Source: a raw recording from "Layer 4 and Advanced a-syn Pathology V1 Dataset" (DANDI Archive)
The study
Alpha-synuclein preformed fibrils, which seed Lewy-like aggregates, were injected into mouse primary visual cortex (V1), and neuronal calcium was imaged there in vivo months later. One arm follows layer 4 at 3-6 months; another follows advanced pathology at 11-13 months in other mice.

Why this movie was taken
It is one of many runs collected to follow V1 activity after injection; it was not chosen for what it shows and may be uneventful. It is a spontaneous run, with no stimulus listed, in live Scnn1a-Cre:GCaMP8s mouse 1004, 4 months after injection; whether it got fibrils or was a control is not stated. Two-photon imaging of GCaMP8s, mainly in layer 4 excitatory neurons: it brightens when they fire and does not label aggregates. Left: fluorescence, fixed contrast. Right: same field, dF/F above each pixel's 30th percentile, 0% (black) to +63% (white); fine speckle is noise, embossed edges are tissue motion. Raw rate 10 Hz, 4 frames averaged (0.4 s per movie frame); 59.6 s excerpt of a 3005-frame run. Frames rigidly aligned and smoothed; bleaching not corrected. Scale not recorded; view may be rotated or mirrored.

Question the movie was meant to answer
What spontaneous calcium activity, if any, do labelled V1 neurons show during this minute, where and when?

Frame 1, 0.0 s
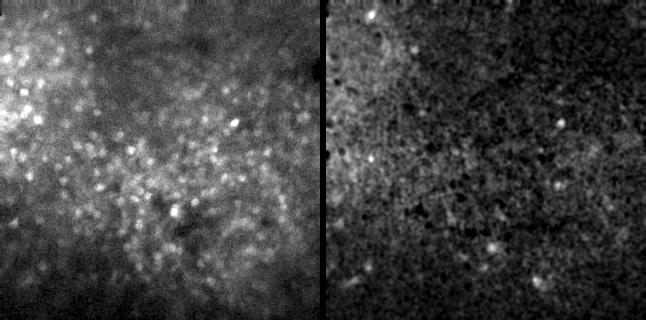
The tissue is living V1, where layer 4 excitatory neurons receive visual input from the thalamus, excite one another and pass activity on to the upper layers. Without a listed stimulus, their firing depends on thalamic drive, recurrent input and arousal. Spikes open voltage-gated calcium channels, and GCaMP8s brightens as it binds the incoming calcium, rising quickly and fading more slowly, so at 0.4 s per frame a burst appears as one transient rather than as separate spikes. In other work, alpha-synuclein fibrils recruit the native protein into aggregates that can disturb synapses and excitability; this run samples activity four months after injection, but the mouse's treatment is unknown and aggregates are unlabelled.

Many compact labelled cell bodies sit in a hazier neuropil of dendrites and axons, and the dimmer zones probably reflect vessels, tissue depth or uneven expression. Resting brightness mixes indicator level with calcium, so the brightest cells need not be firing. At this moment activity is sparse: only a handful of scattered, soma-sized spots stand clearly above their own baseline, while most neurons do not. The neuropil beside the densely bright cell group is also mildly raised, which could be shared synaptic input or a slow baseline drift such as bleaching; later frames should help separate these.

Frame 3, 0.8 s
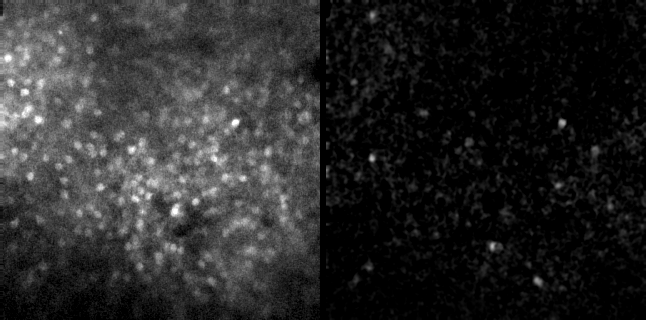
The network settles from a diffuse raised state back to sparse activity in individual cells. The neuropil around the brightly labelled group loses most of its elevation within 0.4 s, and the rest of the field darkens with it. That is too fast for slow bleaching, so my earlier drift explanation is unlikely. The drop could be the end of a shared volley of synaptic input, with dendritic and axonal calcium being cleared. However, somata are slightly softer at 0.0 s than afterwards, and small spots below baseline sat over some of them, so a brief focus shift is an equally good guess.

Several well-separated neurons stay above baseline as the background falls, so their signal is local to the cell; continued firing or slow calcium and indicator decay could each sustain it. In the brightly labelled group, one soma brightens at 0.4 s and has largely faded by 0.8 s, probably a short burst. A second soma, toward the denser cell group beside it, does much the same, more weakly. No coordinated wave links these cells.

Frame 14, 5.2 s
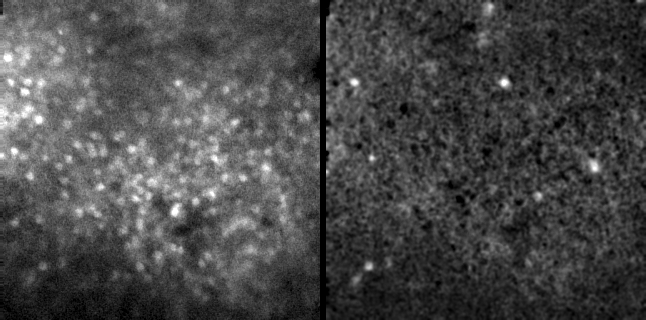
Single neurons take turns being active against a background that rises and falls across the whole field. The neuron that was bright beside the dense group at 0.8 s fades over the next second or so, while two lower cells outlast it, one to about 2 s and the other to about 4 s. A cell near the opposite edge from the brightly labelled group builds from about 1 s, jumps by 2.4 s and stays up. The bright-group neuron that flickered at 0.4 s is fully on by 2.8 s, dips at 3.6 to 4.0 s and recovers by 4.4 s, probably through repeated bursts. Another, faint at 4.4 s, peaks at 4.8 s and is still strong now. Their staggered onsets and wide separation suggest independent recruitment rather than a spreading wave.

The diffuse signal rises at 2.4 s, falls by 3.2 s, then climbs to its highest here. Through 4.8 s the somata stay sharp as it climbs, which favours shared synaptic input to the neuropil, perhaps arousal-linked. At 5.2 s they soften slightly and soma-sized dips reappear, so motion or a focus shift probably adds to the last part of the rise.

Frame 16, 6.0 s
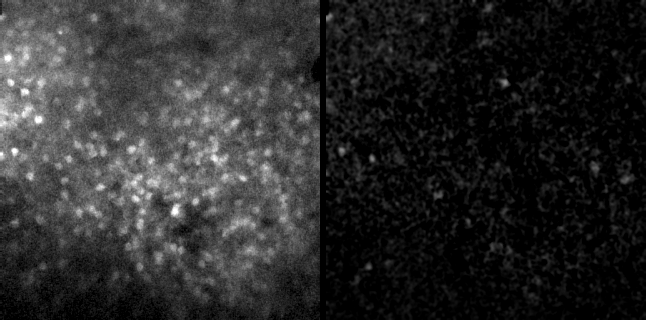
The population drops into another lull: diffuse signal falls across the whole field within 0.8 s, though not below the lulls at 1.6 to 2.0 s and around 3.6 s, and only a few somata remain faintly above baseline. Synaptic drive to the neuropil may have ended, letting calcium clear. However, cell edges are embossed at 5.6 s, so the brain shifted during the fall, and somata sharpen again as the soma-sized dips vanish with the raised background. This strengthens the case for a focus change contributing to this swing, perhaps from a small body movement, which could also accompany a change in arousal.

The neuron in the bright group is largely lost within 0.4 s, so displacement may have sharpened its apparent decay. The cell near the opposite edge fades more gradually. Two other well-separated neurons, one at the margin by the bright group and one beyond that fading cell, stand out at 5.6 s and persist weakly once the embossing clears. They probably fired briefly, though motion makes their onsets uncertain.

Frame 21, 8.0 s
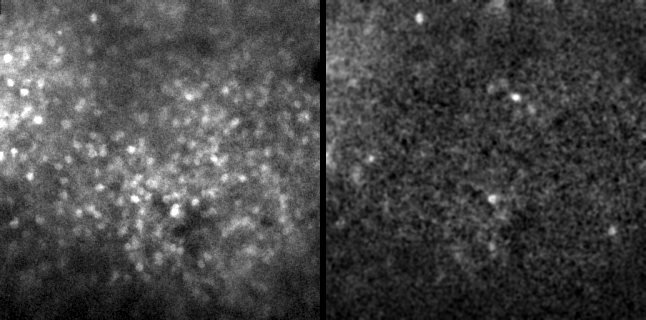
The network passes through a lull and then re-engages in one step. Diffuse signal keeps sinking until 6.8 s. Two neurons fire against that quiet background: one below the brightly labelled group stays up throughout, probably through repeated spiking, while one at the lower edge of the dense group strengthens at 6.4 s and fades after 7.2 s, like a short burst.

Several other neurons then join. One far from the dense group is faint at 7.2 s, two more emerge at 7.6 s, and all three are strong at 8.0 s, when another near the opposite edge from the bright group also appears. The neuropil rises abruptly in that last 0.4 s, most around the bright group. With no embossing, few soma-sized dips and somata nearly as sharp as before, shared synaptic drive, perhaps from thalamus or arousal, becomes more likely than a focus shift for this rise. Their wide separation shows no travelling front.

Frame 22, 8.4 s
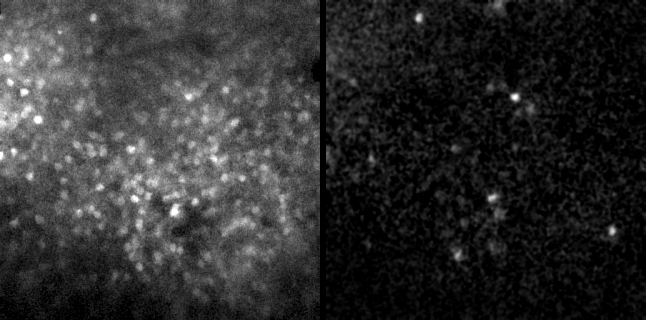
The neurons keep their individual calcium signals while the shared background collapses, so the apparent network-wide re-engagement at 8.0 s lasted only about one movie frame. Diffuse signal falls across the whole field by 8.4 s, including where cells are sparse, leaving only a faint remnant around the brightly labelled group. GCaMP8s and calcium clearance could be fast enough for a brief synaptic volley to end this way, and in other V1 recordings neuropil modulation is highly coherent over at least 200 µm (PMC5519560), so uniformity does not argue against shared drive. The somata change little in sharpness across the rise and fall, which makes a focus change the weaker explanation.

The strong somata beyond the bright group, in the dense group and near the opposite edge hold up, so their activity is not a by-product of the background. Meanwhile a neuron at the lower edge of the dense group, barely visible before, brightens clearly, probably from a new burst. A neuron below the bright group dims, as if its firing has stopped. Recruitment therefore stays cell by cell, with neurons joining and leaving independently.

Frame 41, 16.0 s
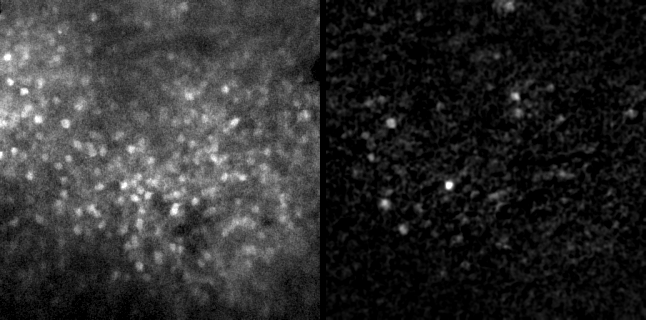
The active set turns over: neurons that carried the earlier activity drop out, while others near the brightly labelled group and on the near side of the dense group join. By 9.6 s the lower dense-group neuron is weak, fading out after 10.4 s, and the one near the opposite edge is dimming too. The neuron beyond the bright group stays strong through 14.8 s, far longer than GCaMP8s usually takes to decay after one burst, so it probably kept spiking; it is dimmer by 16.0 s. A strong dense-group cell lasts through 12.0 s, then fades slowly.

The shared background surges for about one movie frame at 10.0 s and again at 11.6 s, with somata staying sharp, so brief neuropil volleys are likelier than focus shifts. As the second passes, several somata in and beside the bright group appear. A dense-group neuron switches on over the same second, is strong by 12.4 to 12.8 s and stays so to 16.0 s, after the background has fallen, suggesting sustained firing. Another beside the bright group builds gradually. Shared input may have helped recruit some, but embossing at 13.6 and 16.0 s means small shifts could exaggerate the exchange.

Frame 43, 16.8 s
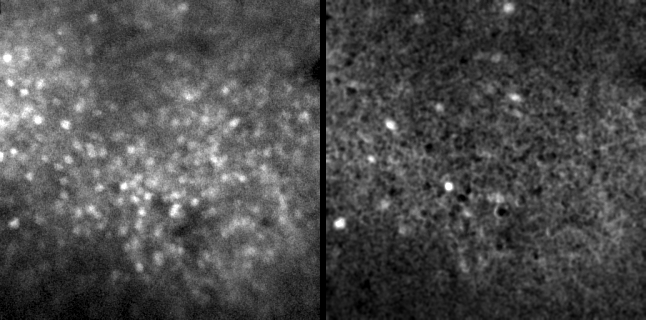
The whole field brightens again as individual neurons keep changing state. Diffuse signal begins to rise at 16.4 s and jumps by 16.8 s, most in the neuropil around the dense group and toward the opposite edge, less in the sparsely labelled margin. Shared synaptic input could drive this, but soma-sized dips return. One bright dense-group soma now has a dark centre and a brighter rim, as expected if it shifted or lost focus. Tissue movement therefore probably contributes, perhaps alongside real, arousal-linked neuropil activity.

Below the brightly labelled group, a neuron switches on within 0.4 s and is conspicuous in fluorescence itself, so it probably fired a strong burst, though a focus change could exaggerate it. A neuron beside the bright group strengthens by 16.4 s and holds, while the sustained dense-group cell stays strong, consistent with continued spiking. Two cells on the near side of the dense group fade even as the background rises, so activity is not increasing uniformly.

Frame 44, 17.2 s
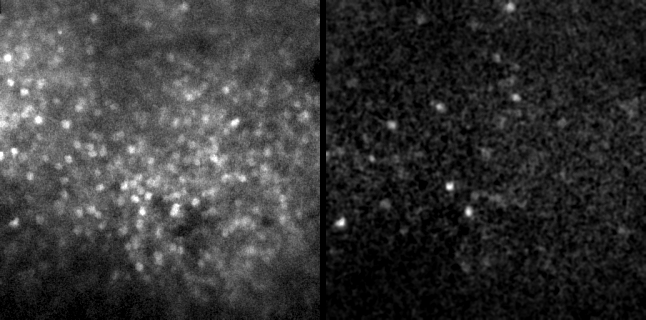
The neurons' own calcium signals outlast the shared one again: diffuse signal collapses across the field within 0.4 s, while several somata stay bright. The soma-sized dips vanish with it, somata sharpen, and the dense-group soma that had a dark centre and bright rim returns to about its baseline. A silenced neuron would not be expected to leave such a rim, so brief displacement or defocus did accompany the 16.8 s brightening and explains its dips. It need not have produced the brightening: rises nearly as large at 8.0, 10.0 and 11.6 s came with sharp somata, so a short synaptic volley, perhaps with a body movement, remains as likely.

The neuron below the bright group stays strong after the background falls, supporting a real burst there, and the sustained dense-group cell also holds. Another neuron at the lower edge of the dense group goes from faint to strong, probably by firing, though returning focus could have unmasked it. The neuron beside the bright group and a smaller one nearby dim, consistent with reduced firing and calcium clearance, but the lost background exaggerates their drop.

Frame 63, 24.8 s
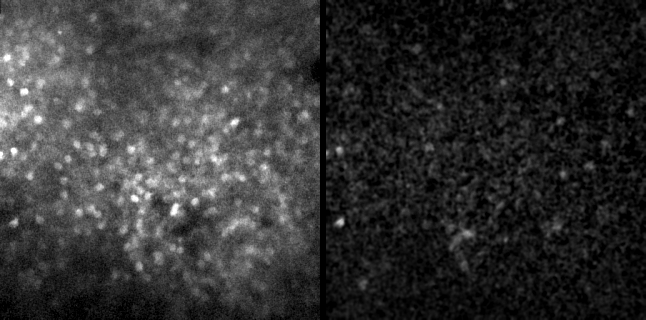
The active set turns over again as sustained firing ends in the dense group and a neuron below the brightly labelled group fires in a second bout. The long-active dense-group cell is weak by 18.4 s and lingers faintly until about 22 s, while its neighbour at the lower edge is gone by 19.2 s, consistent with spiking stopping and calcium clearing. The neuron below the bright group also fades and is absent at 19.6 to 20.8 s, then is strong at 22.4 s and stays so to 24.8 s. A neuron just beside it joins at 22.4 s but fades over the next two seconds. The shared background jumps at that same moment with somata sharp, so common input may have recruited both, with only one continuing to fire.

A cell between the two groups stays raised until 23.6 s, probably through repeated spiking. Diffuse signal is lowest near 20.0, 21.2 to 22.0 and 24.0 s, with brief recoveries at 20.4 and 22.4 to 22.8 s. By 24.8 s a curved patch at the dense group's lower margin brightens; it is not soma-shaped, so active neurites or a slight focus shift could explain it.

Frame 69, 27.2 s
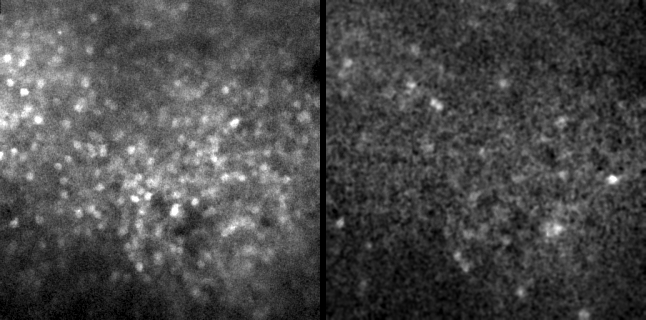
The network sinks into a deep lull and then re-engages, with several scattered neurons becoming active together. Diffuse signal bottoms out at 26.0 s, recovers gradually through 26.8 s, then jumps by 27.2 s. In that last step a neuron near the edge opposite the bright group brightens sharply and is visible in fluorescence itself, so it probably fired a strong burst. Cells between the two groups also appear, while a patch wider than one soma on the far side of the dense group, already faintly raised, strengthens sharply, perhaps from neighbouring neurons or their neurites. Common thalamic or arousal-linked drive could recruit them, with no travelling front. The somata stay sharp through the jump, so the few soma-sized dips probably mark quiet cell bodies against active neuropil more than a focus shift.

A neuron at the lower margin is up by 26.4 s, before the main rise. The neuron below the bright group fades over about two seconds, as if its second bout is ending. The curved patch largely fades by 26.0 s, leaving its origin unresolved.

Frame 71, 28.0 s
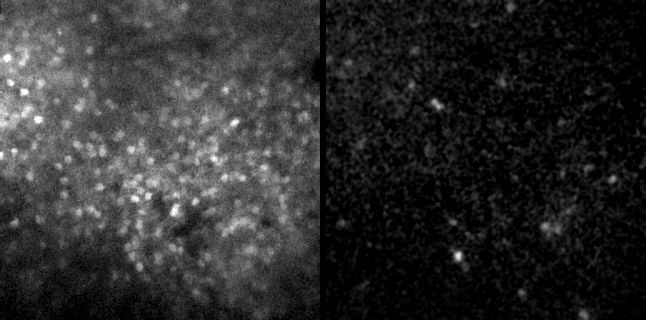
The network's shared re-engagement ends within 0.8 s, but individual neurons keep their own timing. Diffuse signal falls in two steps at 27.6 and 28.0 s. Neuropil calcium is probably clearing after a brief synaptic volley: the few soma-sized dips fade too, but somata were already sharp at the peak and change little as it falls, so returning focus explains little of it.

The neuron near the edge opposite the bright group loses much of its signal by 27.6 s and dims further, fitting a short burst followed by calcium clearance. By contrast, a neuron at the dense group's lower edge strengthens through both steps as its surroundings darken. It is therefore probably firing more, not riding on the background. The cells between the two groups hold, likely through continued spiking.

The broad patch on the dense group's far side weakens and resolves into two adjacent soma-sized spots with surrounding haze. This favours neighbouring co-active neurons, with neurites perhaps adding the haze, over one large source.

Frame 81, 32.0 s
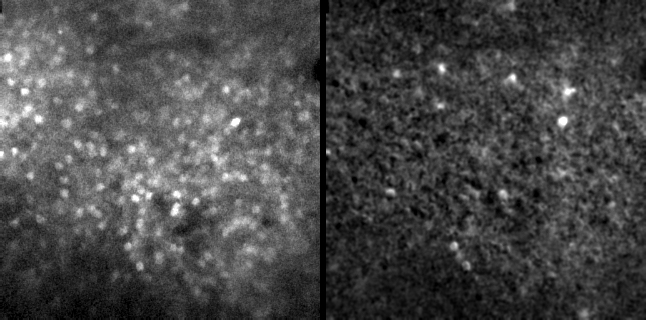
The active set turns over again: firing ends in the earlier cells, and a new, scattered group builds over about a second. At the dense group's lower edge, a neighbour joins the strong neuron by 28.8 s; the first then declines between 30.0 and 31.2 s while the neighbour stays moderately raised, so the local bout winds down without ending in both. The cells between the two groups hold through 29.2 s and then fade, as does the pair on the dense group's far side.

Several neurons beyond the dense group's upper side emerge faintly by 30.8 s and are strong by 32.0 s. One, already bright at rest, brightens further in fluorescence itself, fitting accumulating spikes. Their rough coincidence suggests shared drive, again without a travelling front.

The diffuse signal rises and collapses between 28.0 and 29.2 s, pulses again at 29.6 s, then jumps by 32.0 s. At that jump soma-sized dips return and cell edges are embossed, so the tissue has begun to shift and motion probably contributes. The new cells' earlier onset supports real firing, but their final surge may be exaggerated.

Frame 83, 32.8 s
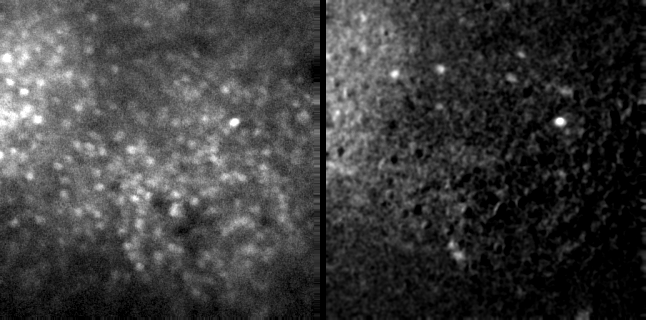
The brain moves relative to the imaging plane, and this dominates the population signal. Dense-group somata lose contrast by 32.4 s, with many soma-sized dips and embossed edges. By 32.8 s tissue around the brightly labelled group has brightened diffusely while the opposite side has darkened. A local synaptic volley could raise one side, but it would not explain the embossing and defocus across the other, so a sideways shift with tilt is likelier, perhaps from a body movement. This strengthens the motion explanation for the 32.0 s surge without excluding real neuropil activity.

Some neurons remain credible through the shift. The one already bright at rest stays strong in fluorescence itself, consistent with continued firing or slow decay. Of two upper neurons nearer the bright group, one holds while the other dips and then strengthens, possibly a new burst or returning focus. Those farther toward the darkened side weaken, but displacement prevents me from reading that as silencing. The pair at the dense group's lower edge blurs together yet persists.

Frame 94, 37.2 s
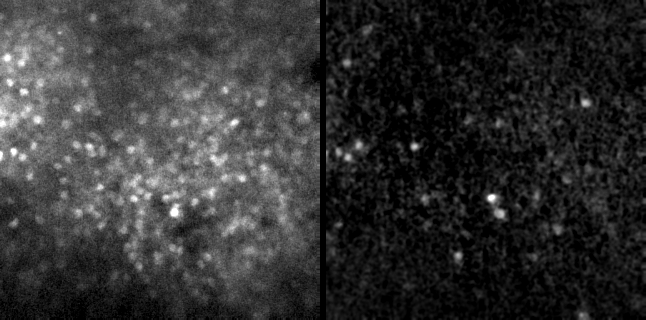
The network recruits a new local group of neurons around the brightly labelled group, then hands activity to the dense group. As the earlier shift settles by 33.6 s, the upper neurons weaken and the cell already bright at rest declines gradually, fitting calcium clearance after firing stops.

At 34.0 to 34.4 s a neuron between the two groups, a pair at the bright group's lower edge and one farther below switch on strongly, visible in fluorescence itself, with at least four weaker neighbours on the side facing the dense group. Embossing and softened somata show that motion accompanies this surge, but the strong cells hold at 35.6 s, when somata are sharp again, so they probably kept spiking. Their joint onset suggests a shared input, perhaps linked to movement or arousal. From 36.8 s they dim together and the one farther below is nearly lost. Somata soften again at 36.8 s, so focus may steepen this fall.

Meanwhile a dense-group neuron builds from 35.2 s and peaks at 36.4 s; its faint neighbour then overtakes it by 36.8 s and stays strong as the background collapses, so this late rise is probably local firing.

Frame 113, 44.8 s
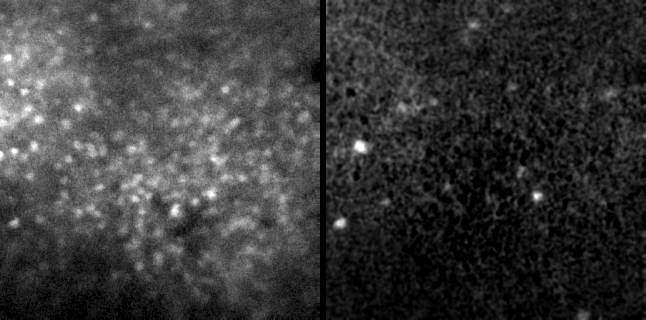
The network falls into another deep lull, then the neurons at and below the brightly labelled group fire again together. The background rises at 38.4 s as the two dense-group neurons fade. The cell between the groups brightens again then as somata sharpen, so lost focus had probably exaggerated its dimming; it is gone by 40.0 s, with the background collapsed. During the lull, the dense-group neuron that fired from about 12 to 18 s is active again from 39.2 to 44.0 s, strongest after 42.4 s, and nearly lost by 44.8 s, probably through repeated spiking. Another dense-group neuron is up from 40.4 to 42.0 s.

At 42.8 s the neuropil surges across the field, most around the bright group, with somata near normal sharpness. One of the bright group's lower-edge pair and the neuron farther below climb with it, are strong in fluorescence itself by 43.6 s, and hold. These are the same cells recruited at 34.0 s, which strengthens the idea of shared input, although its source is unknown. The surge has passed by 43.6 s. A second, smaller rise by 44.8 s comes with clearly softened somata, so a focus shift probably contributes there. The second dense-group neuron is strong again, probably from a new burst.

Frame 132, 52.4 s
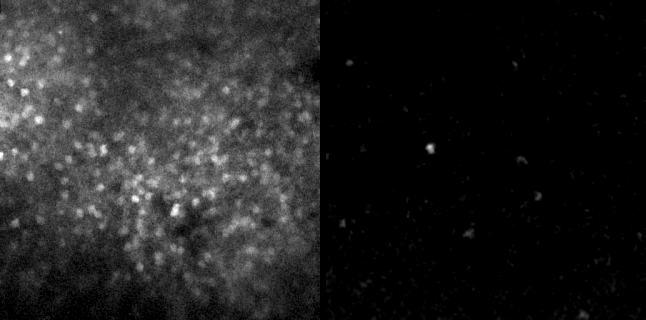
The network passes activity from the neurons at and below the brightly labelled group to a new scattered set, then sinks into its deepest lull so far. The shared background falls by 46.0 s while the earlier cells hold, so their signal is their own. The dense-group neuron is then weak by 47.2 s and lost by 48.4 s. The bright group's lower-edge cell dims at 46.8 s, recovers by 47.6 to 48.0 s and fades after 48.8 s. Somata stay sharp through that dip, so it probably fired a second burst. The neuron farther below stays strong to 48.8 s, probably still spiking, then declines.

The field surges again at 47.6 to 48.0 s, and with it a neuron inside the bright group and one between the groups brighten, fade, and are strong again together at 50.0 s, visible in fluorescence itself; a dense-group cell is weaker. Common drive may have recruited them both times, but they diverge: the bright-group cell fades over about two seconds, while the one between the groups alone stays strong at 52.4 s, fitting longer firing. Two dense-group somata remain faintly raised. Somata are sharp at 52.4 s, so motion need not explain this lull.

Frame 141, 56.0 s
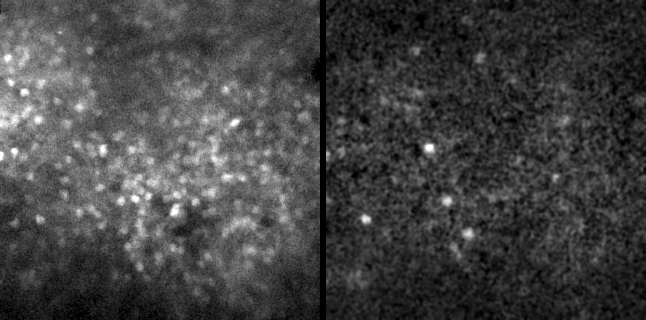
The network climbs out of its deep lull as individual neurons join at different times. The cell between the two groups stays bright throughout and is still strong at 56.0 s, so renewed spiking probably sustains it. A dense-group neuron that was faint at 52.4 s peaks at 54.4 s and fades by about 55.2 s, fitting one short burst and calcium clearance.

A near-side dense-group neuron emerges by 55.2 s and is strong by 56.0 s, while one at the lower edge strengthens from a weak signal. Below the brightly labelled group, the neuron that fired so strongly until about 50 s stays silent. The cell just beside it, which joined it briefly at 22.4 s, starts faintly at 55.2 s and is now strong in fluorescence itself, probably from a burst of its own. The two therefore share input at most some of the time.

Diffuse signal rises gradually from 54.4 s, then more sharply by 56.0 s. Shared drive could recruit these cells and the neuropil together, but somata soften slightly at 56.0 s, so a focus change may contribute a little.

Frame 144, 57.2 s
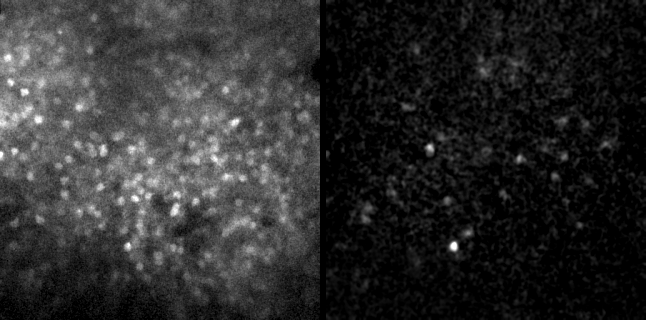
One neuron at the dense group's lower edge fires a strong burst as the population returns toward a lull. From a faint patch at 56.0 s it becomes the brightest active cell by 56.4 s, conspicuous in fluorescence itself. It is still at full strength at 57.2 s, so it probably kept spiking. Its neighbour fades meanwhile, so even adjacent cells keep separate timing.

The newly active neuron below the brightly labelled group declines over about a second, fitting calcium clearance after a short burst. The near-side dense-group neuron holds to 56.8 s and then drops, while the long-active cell between the groups begins to dim. On the dense group's far side, a few somata become weakly active at different times, without a travelling front.

Diffuse signal peaks at 56.4 s and collapses by 57.2 s. Ending synaptic drive is the likelier explanation, because the somata are nearly as sharp at the peak as after it, leaving little room for returning focus.

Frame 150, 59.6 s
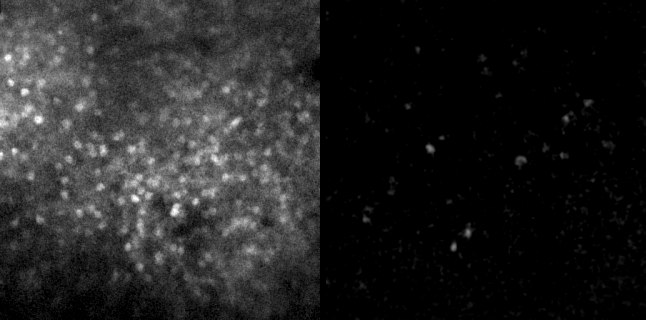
The network ends the minute in another deep lull, with a few neurons keeping their own timing. The strongly active neuron at the dense group's lower edge holds most of its signal to 58.4 s and is weak by 59.6 s, consistent with spiking tapering off and calcium clearing. Its neighbour strengthens at 58.4 to 58.8 s, weakens, and at the end is about as bright as the first.

The cell between the two groups dims to 58.0 s, then recovers at 58.4 s and stays strong at 58.8 s as the background falls. Its earlier dimming was therefore probably a pause, not the end of its bout, and it is still above baseline in the last frame. A neuron toward the opposite edge also brightens at 58.4 s and mostly fades by 59.2 s, like a short burst.

Diffuse signal pulses across the field at 58.4 s, most around the bright group, and is gone by 59.2 s. The somata stay sharp, so brief shared input explains this and the coincident cells better than a focus shift. Two faint spots near the opposite edge at 59.6 s are too late to judge. Nothing here distinguishes fibril effects from normal spontaneous activity.

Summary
Layer 4 excitatory neurons combine thalamic input, recurrent excitation and arousal-dependent drive. GCaMP8s reports their spiking through calcium entry. Over this minute, a small, changing set of scattered neurons was active while most stayed near baseline: of 187 somata clear at rest, typically three at a time stood about 20% above the background. Some showed short transients, such as the bright-group cell at 0.4 s. Others stayed active for seconds, probably through repeated spiking: one beyond the brightly labelled group was strong from 8.0 to 14.8 s, and one between the groups was active from 50.0 s to the end, with a dip near 58.0 s. Loose recruitment appeared around 8.0, 22.4, 27.2, 32.0, 34.0, 43.2, 48.0 and 50.0 s, without a travelling front. Diffuse signal rose and collapsed repeatedly across the whole field, with lulls near 3.6, 6.8, 24.0, 40.0, 52.4 and 59.6 s. Some rises came with softened or shifted somata, most clearly at 16.8, 32.4–34.8, 36.8 and 44.8–45.2 s. Others, at 8.0, 10.0, 11.6, 27.2, 42.8, 47.6, 56.4 and 58.4 s, came with somata close to their usual sharpness, so focus loss is a poor explanation there.

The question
The movie answers this partly. Labelled neurons clearly show sparse, mostly asynchronous activity throughout the minute, across the bright group, the dense group and the tissue between and beyond them. The best evidence comes from cells that stay bright as the background falls while somata are sharp: 8.4, 17.2, 28.0, 46.0 and 58.8 s. Part of the shared activity is probably neuropil input, because it rises by 10–17% in one or two movie frames without defocus; a change in overall light level is not fully excluded, and 32.4–32.8 s is the least reliable moment. Spike counts, and cells firing steadily enough to raise their own baseline, cannot be read. Similar field-wide swings occur in another run of this mouse and in two other mice, but treatment is unknown in all of them and aggregates are unlabelled, so nothing here identifies a fibril effect.

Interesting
1. Certain neurons recur together. One cell at the bright group's lower edge and one below it fire together from 34.0 and again from 43.2 s, and their signals correlate over the minute (r about 0.8, above every time-shifted comparison), although the lower one also fires alone at 16.8 and 22.4 s. Two neighbouring dense-group somata are raised at both 8.4 and 37.2 s, but their correlation is within chance. Confidence is moderate for the first pair, low for connection. Test: correlations across the full run after motion correction, then paired recordings.

2. Resting brightness poorly predicts activity: several of the brightest somata rarely rise above baseline, and the rank correlation between the two is only about 0.2. They may have high expression, altered calcium handling or steady firing that the percentile baseline hides. Confidence is moderate for the mismatch, low for cause. Test: a co-expressed red reference marker, visual stimulation and targeted electrophysiology.

3. Background surges come in two kinds, with and without tissue displacement. Body movement could shift focus while arousal drives neuropil, and the sharp surges could be synaptic volleys without movement. Confidence is high that motion accompanies some, moderate that the sharp ones are not focus changes, low that arousal drives either. Test: record running and pupil size, and image a calcium-insensitive marker simultaneously.

